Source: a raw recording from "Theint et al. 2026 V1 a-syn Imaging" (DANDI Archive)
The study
Lewy body dementias involve alpha-synuclein aggregates in cortical neurons and impaired visual perception. The authors injected primary visual cortex (V1) of Thy1-jRGECO1a mice with alpha-synuclein pre-formed fibrils, which seed aggregates, or a control solution, and imaged the awake mice through a cranial window over the following months.

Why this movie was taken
It is one of many recordings collected to measure spontaneous and visually evoked activity. Here the head-fixed mouse faces a black screen, 6 months after injection; whether it received fibrils or control is not stated. The field is in upper layers of V1, exact depth not given. jRGECO1a, a red calcium indicator, brightens in neurons and their processes when they fire; aggregates are not reported. Left: fluorescence. Right: rise above each pixel's 30th percentile in this clip (black 0%, white +60%), smoothed; faint flickering grain is photon noise. The 59.6 s excerpt (150 frames, about 0.4 s apart) averages 4 raw frames per frame, which blurs fast events. Frames were rigidly aligned; motion in depth and bleaching are uncorrected. Pixels 1.1 µm. The clip was not chosen for its content and may be uneventful.

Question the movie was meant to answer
How much spontaneous activity do neurons and their processes show without visual stimulation, where, and when?

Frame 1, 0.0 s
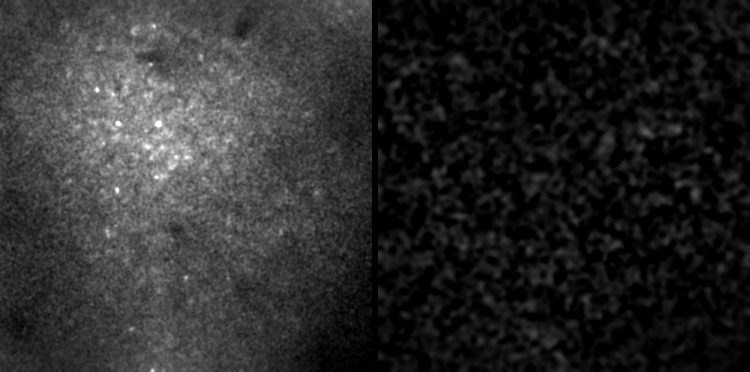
This patch of upper-layer V1 is quiet at the start, with no neuron or process clearly firing above its own baseline. The Thy1 promoter drives jRGECO1a mainly in excitatory pyramidal neurons, so the diffuse glow is probably a dense neuropil of their dendrites and axons, with out-of-focus cell bodies adding to it. The compact bright points, a few micrometres across, could be apical dendrites cut in cross-section. They could equally be indicator stored in lysosomes, where jRGECO1a is known to collect, leaving bright puncta that respond less [PMC4846379]; steady brightness alone does not mean activity. The dark gaps are probably blood vessels, which carry no indicator.

When a pyramidal neuron spikes, calcium enters through voltage-gated channels, binds jRGECO1a and brightens it within tens of milliseconds. In V1 cells of Thy1-jRGECO1a mice the signal then halves in only about 110 to 180 ms [PMC6181368], so a brief burst should be mostly gone 0.4 s later. In awake cortex without patterned input, such firing is driven by recurrent and long-range connections and by arousal or movement, often sparse in upper layers. Seeded alpha-synuclein could alter that balance, but this animal's treatment is unknown.

The rise map holds mostly grain at photon-noise level, including in the close-up. One faint pair of patches in the neuropil is slightly stronger, too weak to call a response. The following minute tests whether cells or processes break this silence, singly or together.

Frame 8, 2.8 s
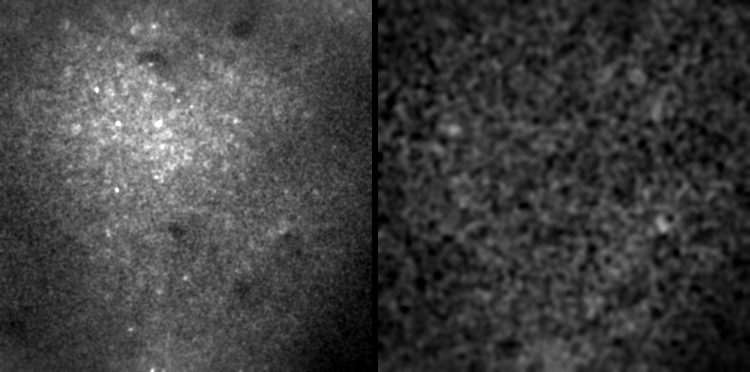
The neuropil breaks its silence at the end of this interval. Calcium signal stays within about 5% of baseline until 2.4 s, when it lifts most in the lower right, and by 2.8 s it is up by about 11% across the whole field. Such a shared rise probably means that many dendrites and axons receive a common drive. Arousal or movement could provide it without visual input, but behaviour is not shown, and in darkness most layer 2/3 excitatory cells of mouse V1 respond little to running [PMC5030095].

Two structures, far apart and each about 10 µm wide, rise about a fifth above this background, as small somata firing with the shared event would. Earlier, one compact structure near the upper edge fires on its own: it is up by a fifth at 1.2 s and a third at 1.6 s, and is almost back by 2.0 s.

The pattern of steady cells, points and vessels stays the same through the broad rise, so a change of depth is an unlikely cause. How fast the rise falls will help decide.

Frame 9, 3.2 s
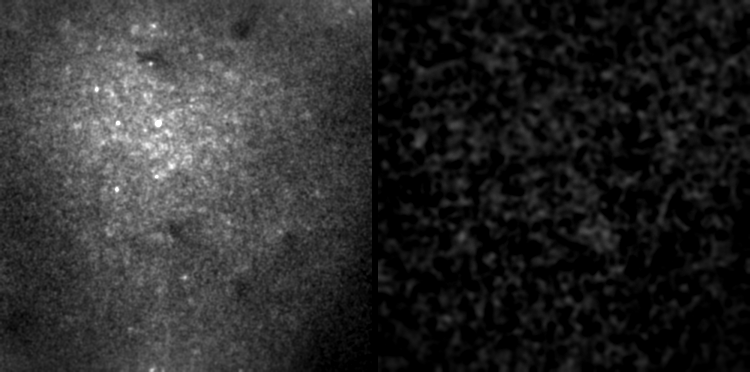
The shared rise is brief: within one 0.4 s step the neuropil falls from about 11% to 2% above baseline, and the two compact structures lose most of their extra brightness too. This is the speed a short, common burst should have. In V1 cells of Thy1-jRGECO1a mice the signal halves in about 110 to 180 ms [PMC6181368], so only about a tenth to a fifth of the peak should remain 0.4 s later.

The tissue gives little sign of having moved. The dark gaps, likely vessels, and the steady points around them keep their contrast and position, and their small differences in outline are no larger than photon noise. A common synaptic drive to many dendrites and axons is therefore the better reading. A momentary change in illumination could also lift the whole field, but it would not explain the two local excesses.

A small neuropil patch near the lower dark gap stays slightly above its surroundings, but too weakly to call local activity.

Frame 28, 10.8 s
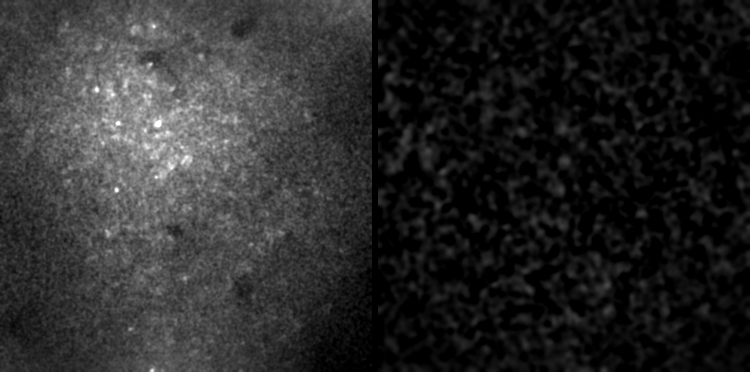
Upper-layer V1 is mostly quiet over these seven seconds, but two cells probably fire on their own. The structure near the upper edge that brightened at 1.6 s does so again: it stays up by 20 to 30% from 5.2 to 6.0 s, and rises by a quarter to over a third at 9.2 and 9.6 s before returning to baseline by 10.0 s. It is about 10 µm wide, the size of a small soma, and steady structures around it do not change, so repeated sparse firing explains it better than a process drifting through focus.

A second cell, ring-shaped and lying below and to the side of the brightest central point, rises by about a quarter at 10.4 s and is weaker at 10.8 s, the first sign of activity there.

The neuropil lifts by only a few percent: more on the left at 7.6 to 8.0 s, and by about 8% in the lower right at 9.2 s, nearly gone by 9.6 s. Such uneven rises suit weak input reaching different groups of dendrites and axons. No field-wide rise like that at 2.8 s recurs.

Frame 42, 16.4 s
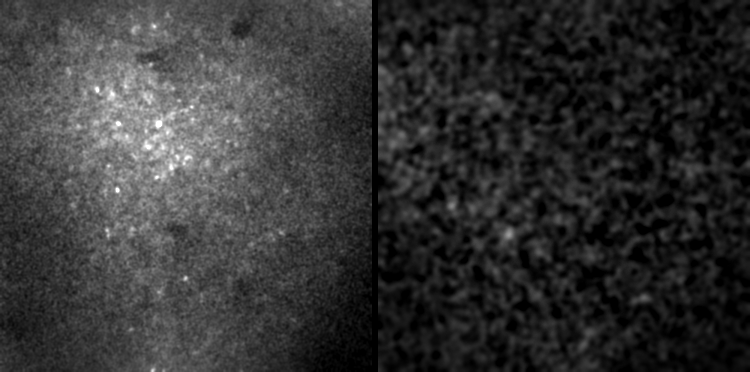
One neuron fires clearly while the neuropil only rises and falls weakly. The ring-shaped cell below and to the side of the brightest central point is up by about a fifth at 11.6 s and by 35 to 40% at 12.0 s, then is back at baseline by 12.4 s. Its bright rim around a darker centre is typical of a pyramidal soma, because jRGECO1a carries an export signal that keeps it out of the nucleus [PMC6181368]. The neighbouring profiles and the vessels do not change with it, so a burst of spikes is more likely than refocusing. A compact structure beside the central point also lifts, more weakly, at 11.6 s.

Neuropil calcium is up by 3 to 4%, mostly in the upper part, at 11.2 to 12.0 s, sinks to its lowest at 13.2 s, lifts again at 14.4 to 14.8 s, and reaches 6% at 16.4 s, slightly more on the left. These shifting rises of a few percent would suit weak input reaching different groups of dendrites and axons.

Two small structures rise by about a quarter at 16.4 s, for one frame only, so they remain weak candidates for firing.

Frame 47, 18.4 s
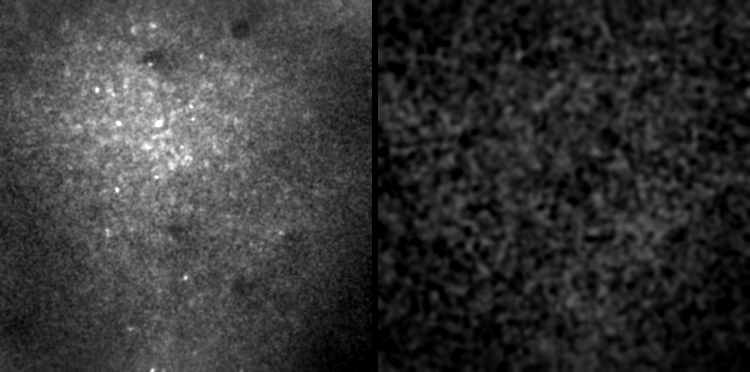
The neuropil shows no sustained firing over these two seconds, but it rises twice for a moment. The left-sided rise is gone by 16.8 s, a rise of about 6%, mainly in the upper field, appears at 17.2 s, and signal is back at baseline at 17.6 and 18.0 s. By 18.4 s it is up by about 7% across the field, slightly more at the lower right.

Losing a broad rise within one 0.4 s step is what brief firing should give, because jRGECO1a in these mice loses half its signal in under 0.2 s [PMC6181368]. Weak, short-lived input to different groups of dendrites and axons therefore remains a good reading, particularly as the rises favour different parts of the field. The vessels and steady structures hold their pattern throughout, so refocusing has little support.

One small structure at the lower right brightens by about a third at 17.2 s and is mostly gone by 17.6 s, with a small remnant, as a brief response in a small soma or process would be. The two small structures raised at 16.4 s have faded by 16.8 s.

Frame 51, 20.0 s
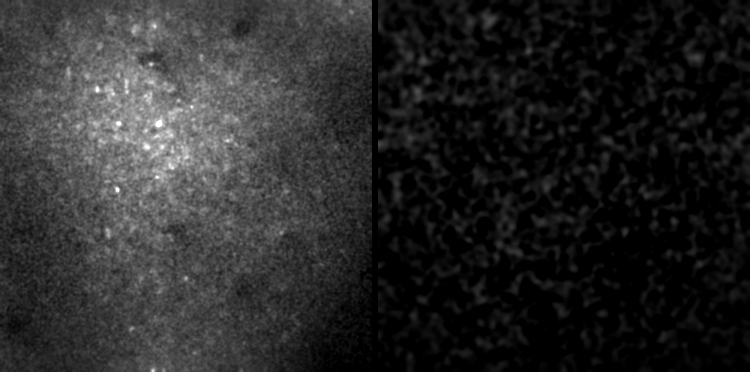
The neuropil holds a weak rise for a little over a second, then returns to baseline. Calcium signal is 5 to 7% above baseline from 18.4 to 19.6 s across the field, and about half a percent above it at 20.0 s. Because jRGECO1a in these mice loses half its signal in under 0.2 s [PMC6181368], a rise lasting this long needs continuing or repeated input to many dendrites and axons, and the quick loss at the end fits that input stopping. Vessels and steady structures keep the same pattern through the drop, so a depth shift is not needed to explain it.

The structure near the upper edge is up by about a fifth at 19.6 and 20.0 s, staying raised as the neuropil falls. This is weaker than its earlier bouts but at the same place, so modest firing is likely. The small patches at the lower right at 18.8 s and the lower left at 19.6 s barely exceed the grain and are not convincing local input.

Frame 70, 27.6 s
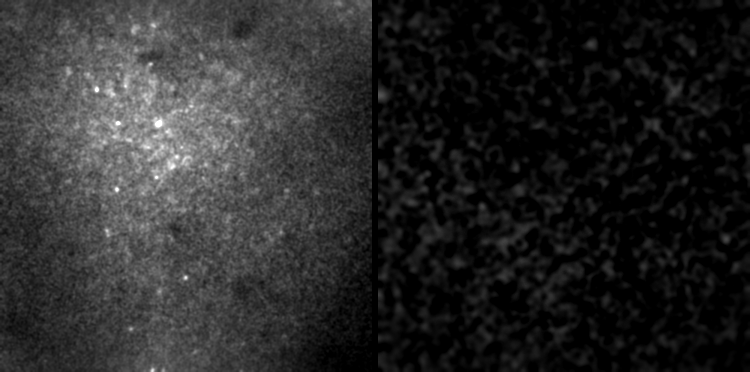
Several small structures fire briefly in upper-layer V1 while the neuropil stays near baseline apart from one modest rise. The ring-shaped cell rises by about a fifth at 21.2 s, as the neuropil sits slightly below baseline, and a lower-right structure by about a quarter at 22.0 s, amid a field-wide rise of 4%. A soma-sized structure near the upper edge is raised by a quarter at 25.2 and 25.6 s. A neighbour just below it follows, raised from 25.6 s, strongest at 26.0 s and again at 26.8 s. The upper-edge structure active earlier brightens once more at 27.2 s. Several of these events span more than one frame, against steady surroundings, which suits sparse firing one after another.

Neuropil signal dips at 24.4 s, then reaches about 8% in the lower right at 24.8 and 25.2 s, less elsewhere, and falls over the next 0.8 s. That decline is slower than jRGECO1a itself, so input to these dendrites and axons probably waned gradually, perhaps with arousal. The vessels hold their contrast, so refocusing is an unlikely cause.

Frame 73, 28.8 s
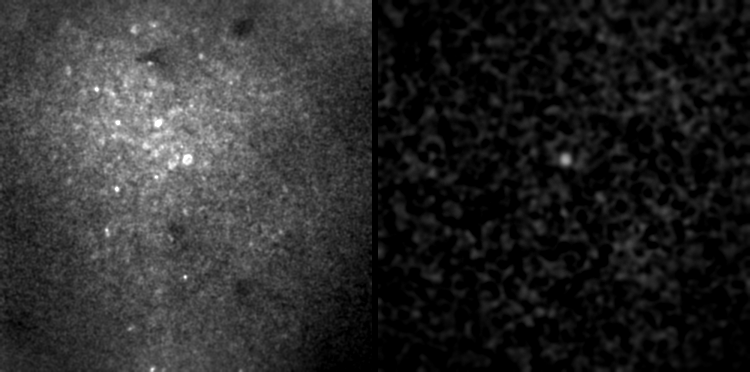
The ring-shaped cell fires twice against quiet neuropil. It lies below and to the side of the brightest central point and resolves as a bright ring with a darker centre, as expected for a pyramidal soma because jRGECO1a is largely kept out of the nucleus. It is near baseline at 27.6 s, rises by about a third at 28.0 s, weakens to about a fifth at 28.4 s and is up by a third again at 28.8 s. Two bouts of firing, with partial calcium clearance between them, would fit this sequence.

The neuropil around it changes by only a few percent, a neighbouring ring-shaped profile stays within a few percent of its baseline, and the vessels keep their contrast. The ring looks sharper because its cytoplasm is brighter, so refocusing is a poor explanation.

A small structure toward the upper left also brightens by about a quarter at 28.4 s, in the fluorescence as well, and is near baseline by 28.8 s: probably one brief event in another small soma or dendrite.

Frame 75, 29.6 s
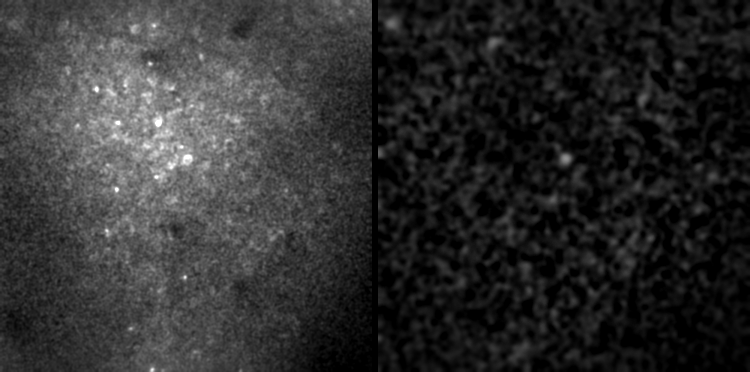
The ring-shaped cell fires most strongly here, together with a field-wide neuropil rise. At 29.2 s its calcium climbs to at least 60% above baseline, enough to saturate the displayed image so that its dark centre can no longer be judged. The small upper-left structure that rose at 28.4 s brightens about as much, and a fainter one appears below the ring. The neuropil rises by about 14%, the largest rise so far, so a shared drive, possibly arousal, may have recruited these elements together.

By 29.6 s the neuropil has fallen to about 4%. All three structures keep part of their signal: the ring is still up by more than a quarter, the upper-left structure by about a fifth and the faint one by half its peak. A signal that halves in under 0.2 s [PMC6181368] should be nearly gone after one instantaneous burst, so the ring probably kept firing. Vessels and steady structures look the same in both frames, so firing explains this event far better than movement in depth.

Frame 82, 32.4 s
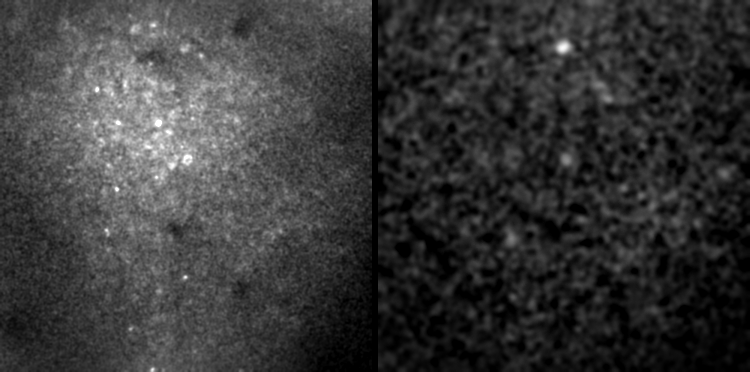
The ring-shaped cell fires again on its own before the field lights up. Its signal is nearly back to baseline at 30.0 s, returns by about a fifth at 30.4 s and surges by at least 40% at 30.8 s, while the neuropil is up by less than 2%. It falls to about 15% at 31.2 s and a tenth by 31.6 s. A rise this large in one soma amid quiet neuropil is strong evidence of a private burst of spikes rather than movement or a common drive.

The neuropil then sinks to one of its lower levels at 31.6 s and stays low at 32.0 s. By 32.4 s it is up by about 8% across the field, most in the upper part. A structure about 10 µm wide near the upper edge, beyond the upper dark gap, rises by nearly half in the same frame, and the ring rises moderately, by about a fifth above its surroundings. A shared input such as arousal may have recruited them together. The vessels do not change measurably, so refocusing is not needed to explain the new rise.

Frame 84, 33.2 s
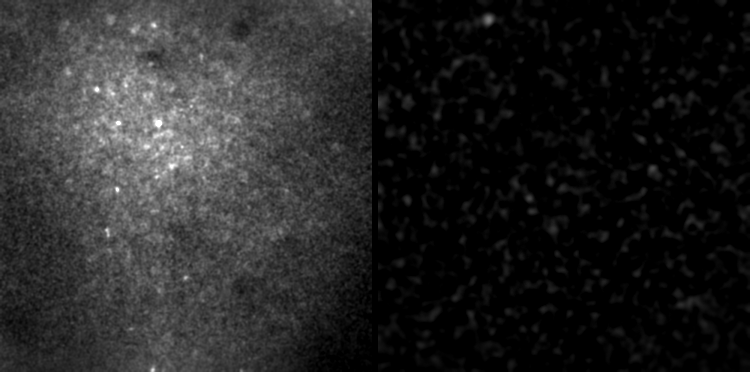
The neuropil loses its broad rise in two steps, from about 8% to 4% at 32.8 s and to slightly below baseline by 33.2 s, with no field-wide firing left. Brief firing followed by weaker input would give this course, since jRGECO1a alone clears most of its signal within 0.4 s. The ring-shaped cell declines alongside, from about a fifth above its surroundings to a seventh and then to baseline.

The structure beyond the upper gap keeps about a fifth of its rise at 32.8 s. That is what a signal halving in under 0.2 s [PMC6181368] should leave, so a single brief burst in this soma-sized structure fits well, and passage through focus is not needed.

At 33.2 s the other upper-edge structure, the one that brightened at 1.6, 5.6, 9.6 and 27.2 s, rises by about a third against silent neuropil, after a smaller lift at 32.8 s. Its repeated return at one place suits isolated firing of one cell.

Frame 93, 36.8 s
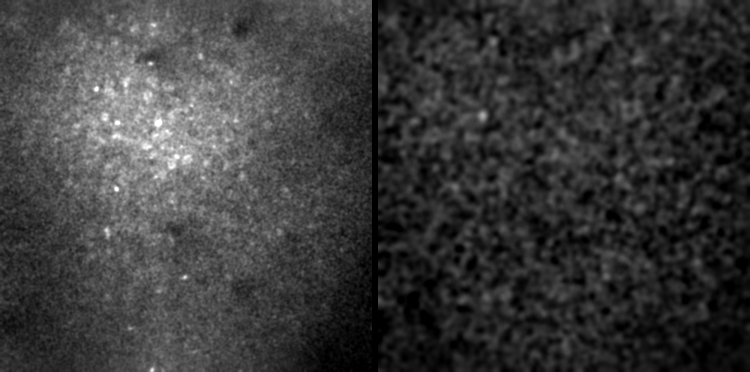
Two cells fire on their own before a broad rise ends this interval. The upper-edge structure stays up by about 40% at 33.6 s and a quarter at 34.0 s, nearly recovers by 34.4 s, and rises again by about a quarter at 35.2 s. The ring-shaped cell brightens by about 30% at 34.8 s, with the neuropil up by only 4%. Both events belong to structures active earlier and stand out from steady neighbours, so sparse firing is the likely cause.

Neuropil signal is low through 34.4 s, lifts by 2 to 4% from 34.8 to 35.6 s, and falls below baseline by 36.4 s. At 36.8 s it jumps to about 9% across the field. Shared input to many dendrites and axons could cause this, perhaps with arousal.

A compact, ring-like structure well to the side of the brightest central point rises by about a third in the same frame, having begun to lift at 36.4 s, and the small upper-left structure rises by a fifth. They probably fire with the shared event. Vessels and steady points do not change measurably, so newly focused tissue is the weaker explanation.

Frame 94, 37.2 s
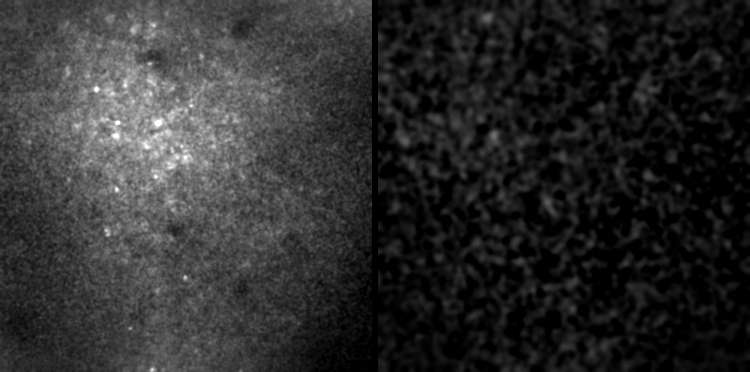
The neuropil loses most of its broad rise within one 0.4 s step, from about 9% to 3%, with a remnant of about 5% in the upper left. With an indicator that halves in under 0.2 s [PMC6181368], a brief shared burst followed by a little continuing input on that side would give this course.

The structure raised at 36.8 s falls from a third to about a tenth above its surroundings, a remnant consistent with calcium clearance. Another compact structure, below and to the side of it, rises by about a quarter, also in the fluorescence, having begun to lift at 36.8 s. Two small cells or dendrites firing in turn is the simplest reading. The vessels and the steady bright points keep the same arrangement and contrast, so the drop does not need a depth shift.

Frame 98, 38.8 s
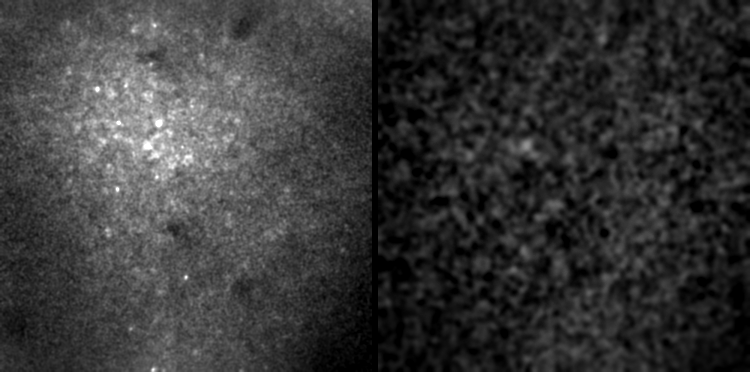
The ring-shaped cell active since 10.4 s fires again, and a second structure fires with it, between brief neuropil rises. At 38.0 s the ring rises by about a quarter to 30%, and a structure farther to the side of the brightest central point, with a short tail, rises by about 40%. The tail suggests a soma with the start of a dendrite, or a dendrite. By 38.4 s the neuropil has fallen to slightly below baseline, yet the ring keeps about a fifth and the other structure about 15%. Signal that outlasts the neuropil in this way favours firing in these cells.

Neuropil calcium is 2% above baseline at 37.6 s, 5% at 38.0 s, just below baseline at 38.4 s and nearly 8% at 38.8 s. Alternation this fast is within reach of jRGECO1a, whose signal halves in under 0.2 s in these mice [PMC6181368], so brief, repeated input to many dendrites and axons is plausible.

At 38.8 s a structure below the central point is slightly brighter than its surroundings. Its excess is about a tenth, too weak to separate from the shared rise.

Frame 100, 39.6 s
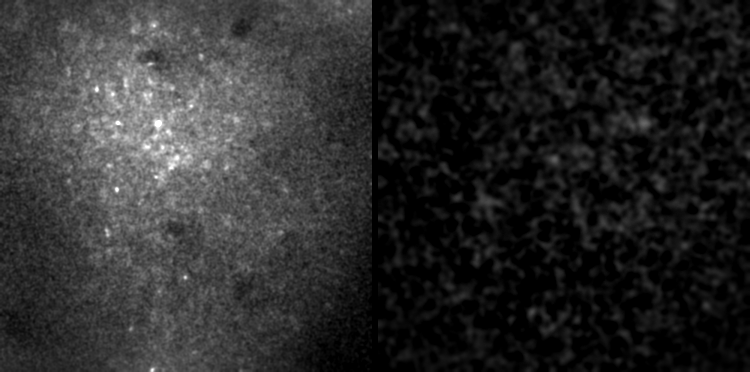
The neuropil makes its second-largest rise so far: from nearly 8% at 38.8 s it climbs to about 12% across the whole field at 39.2 s, then falls to 2% by 39.6 s. A shared input to many dendrites and axons over at least two frames would give this build-up. The loss leaves about a sixth of the peak after 0.4 s, as expected for an indicator that halves in under 0.2 s [PMC6181368], so calcium clearance alone can explain it. The vessels and steady points keep their contrast, which gives little support to movement in depth.

A few small structures exceed the shared rise at 39.2 s. The upper-left structure that fired at 29.2 s is up by about a quarter over its surroundings. One near the lower central gap is up by 30% and keeps about a tenth at 39.6 s. Both probably fire with the common event. The structure below the brightest central point has lost its slight excess by 39.2 s, and the ring-shaped cell is only weakly raised. The faint patches left at 39.6 s are too weak to establish local firing.

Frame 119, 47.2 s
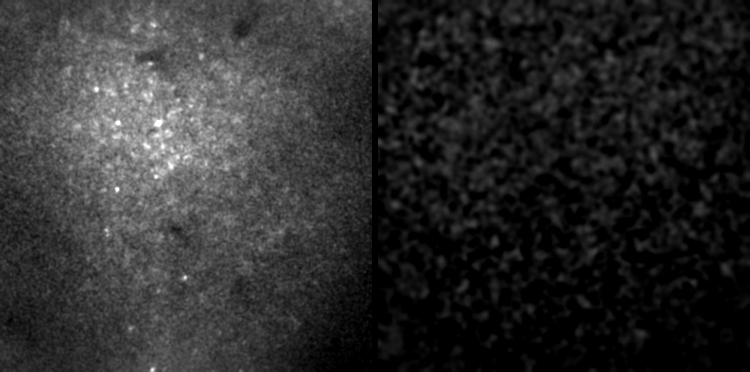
Separate cells fire one at a time during one of the quietest stretches of neuropil. At 40.4 s the structure beyond the upper gap that fired at 32.4 s brightens again by over 40%, with the neuropil up by only 2%, and keeps about an eighth at 40.8 s. At 42.4 s a structure on the right rises by about 40% during a weak, mainly lower-right neuropil rise of about 5%. At 43.6 s one in the upper field, active before at 26.0 s, rises by a quarter.

The ring-shaped cell, the same soma as at 28 to 30.8 s, is up by about a quarter at 44.8 s, weaker at 45.2 and 45.6 s, and raised by a fifth at 46.0 and 46.4 s before falling to baseline at 46.8 s. Low-rate firing would fit. It precedes and outlasts most of the neuropil change, and nearby structures hold still.

Neuropil signal is below baseline for most of 41.2 to 44.0 s, creeps to about 4% by 46.0 s, dips at 46.8 s, and at 47.2 s is up by 4 to 5% in the upper half only. That uneven return suits regional input.

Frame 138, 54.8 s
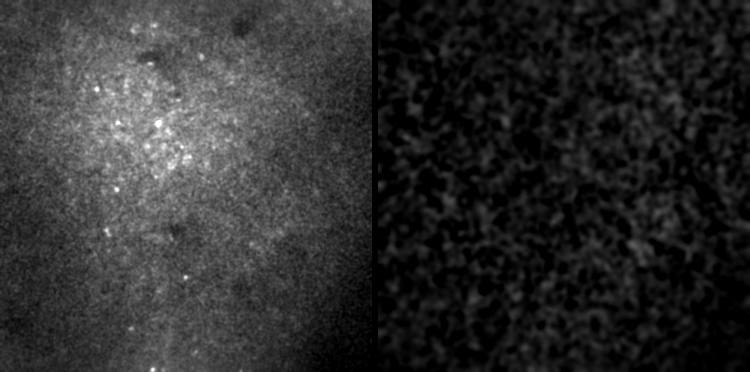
Small structures brighten one after another in upper-layer V1, and the neuropil has one longer, weak rise. At 47.6 s the neuropil is up by 6% and two structures stand out: the upper-left one that fired at 29.2 s, by over a third, and one next to the brightest central point, by about 30%. At 48.4 s the upper-field structure active at 26.0 and 43.6 s rises by over 40% and keeps about half of that at 48.8 s. At 51.2 s a structure closer to the central point rises by nearly 40% and declines over the next 0.8 s, while the ring-shaped cell follows with about a quarter at 51.6 s. Another is raised by a quarter at 52.0 and 52.4 s. These staggered rises, several with a falling tail, suit sparse firing in separate small somata.

The neuropil touches 5% for one frame at 50.0 s, then reaches 5% again at 51.2 s and declines gradually to baseline by 53.2 s. This is slower than jRGECO1a clearance, so shared input probably waned over a second or more. By 54.8 s a lift of about 3% returns, most in the upper right, too weak to assign.

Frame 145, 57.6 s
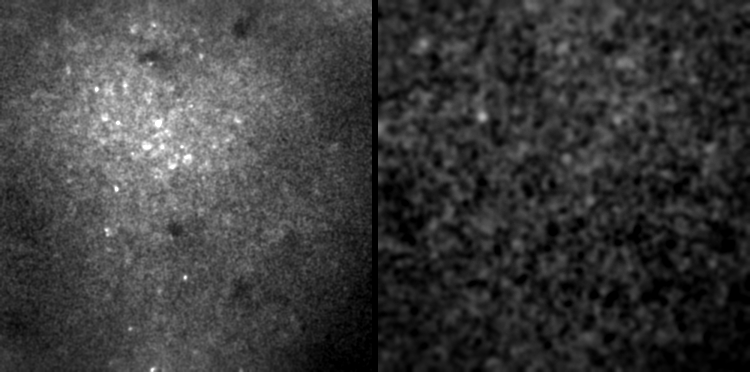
The neuropil of upper-layer V1 falls to one of its lowest levels, then regains calcium step by step. The lift of about 3% at 54.8 to 55.6 s is gone at 56.0 s, and signal is lowest at 56.4 s. It is up by 3 to 4% at 56.8 s, by 6 to 8% in the upper half and only 1 to 2% in the lower at 57.2 s, and by about 10% across the field at 57.6 s, still strongest in the upper part. Because jRGECO1a clears most of its signal between frames, this build-up over a second needs growing or repeated input to many dendrites and axons, starting in the upper part. The pattern of steady structures does not change as it builds, so a tilt or depth drift is unlikely.

The ring-like structure well to the side of the brightest central point, which fired at 36.8 s, is active again: up by about a fifth at 56.8 s, weaker at 57.2 s, and by over a third at 57.6 s. Firing before and with the shared rise, at the same place as before, makes it a good candidate for a spiking soma.

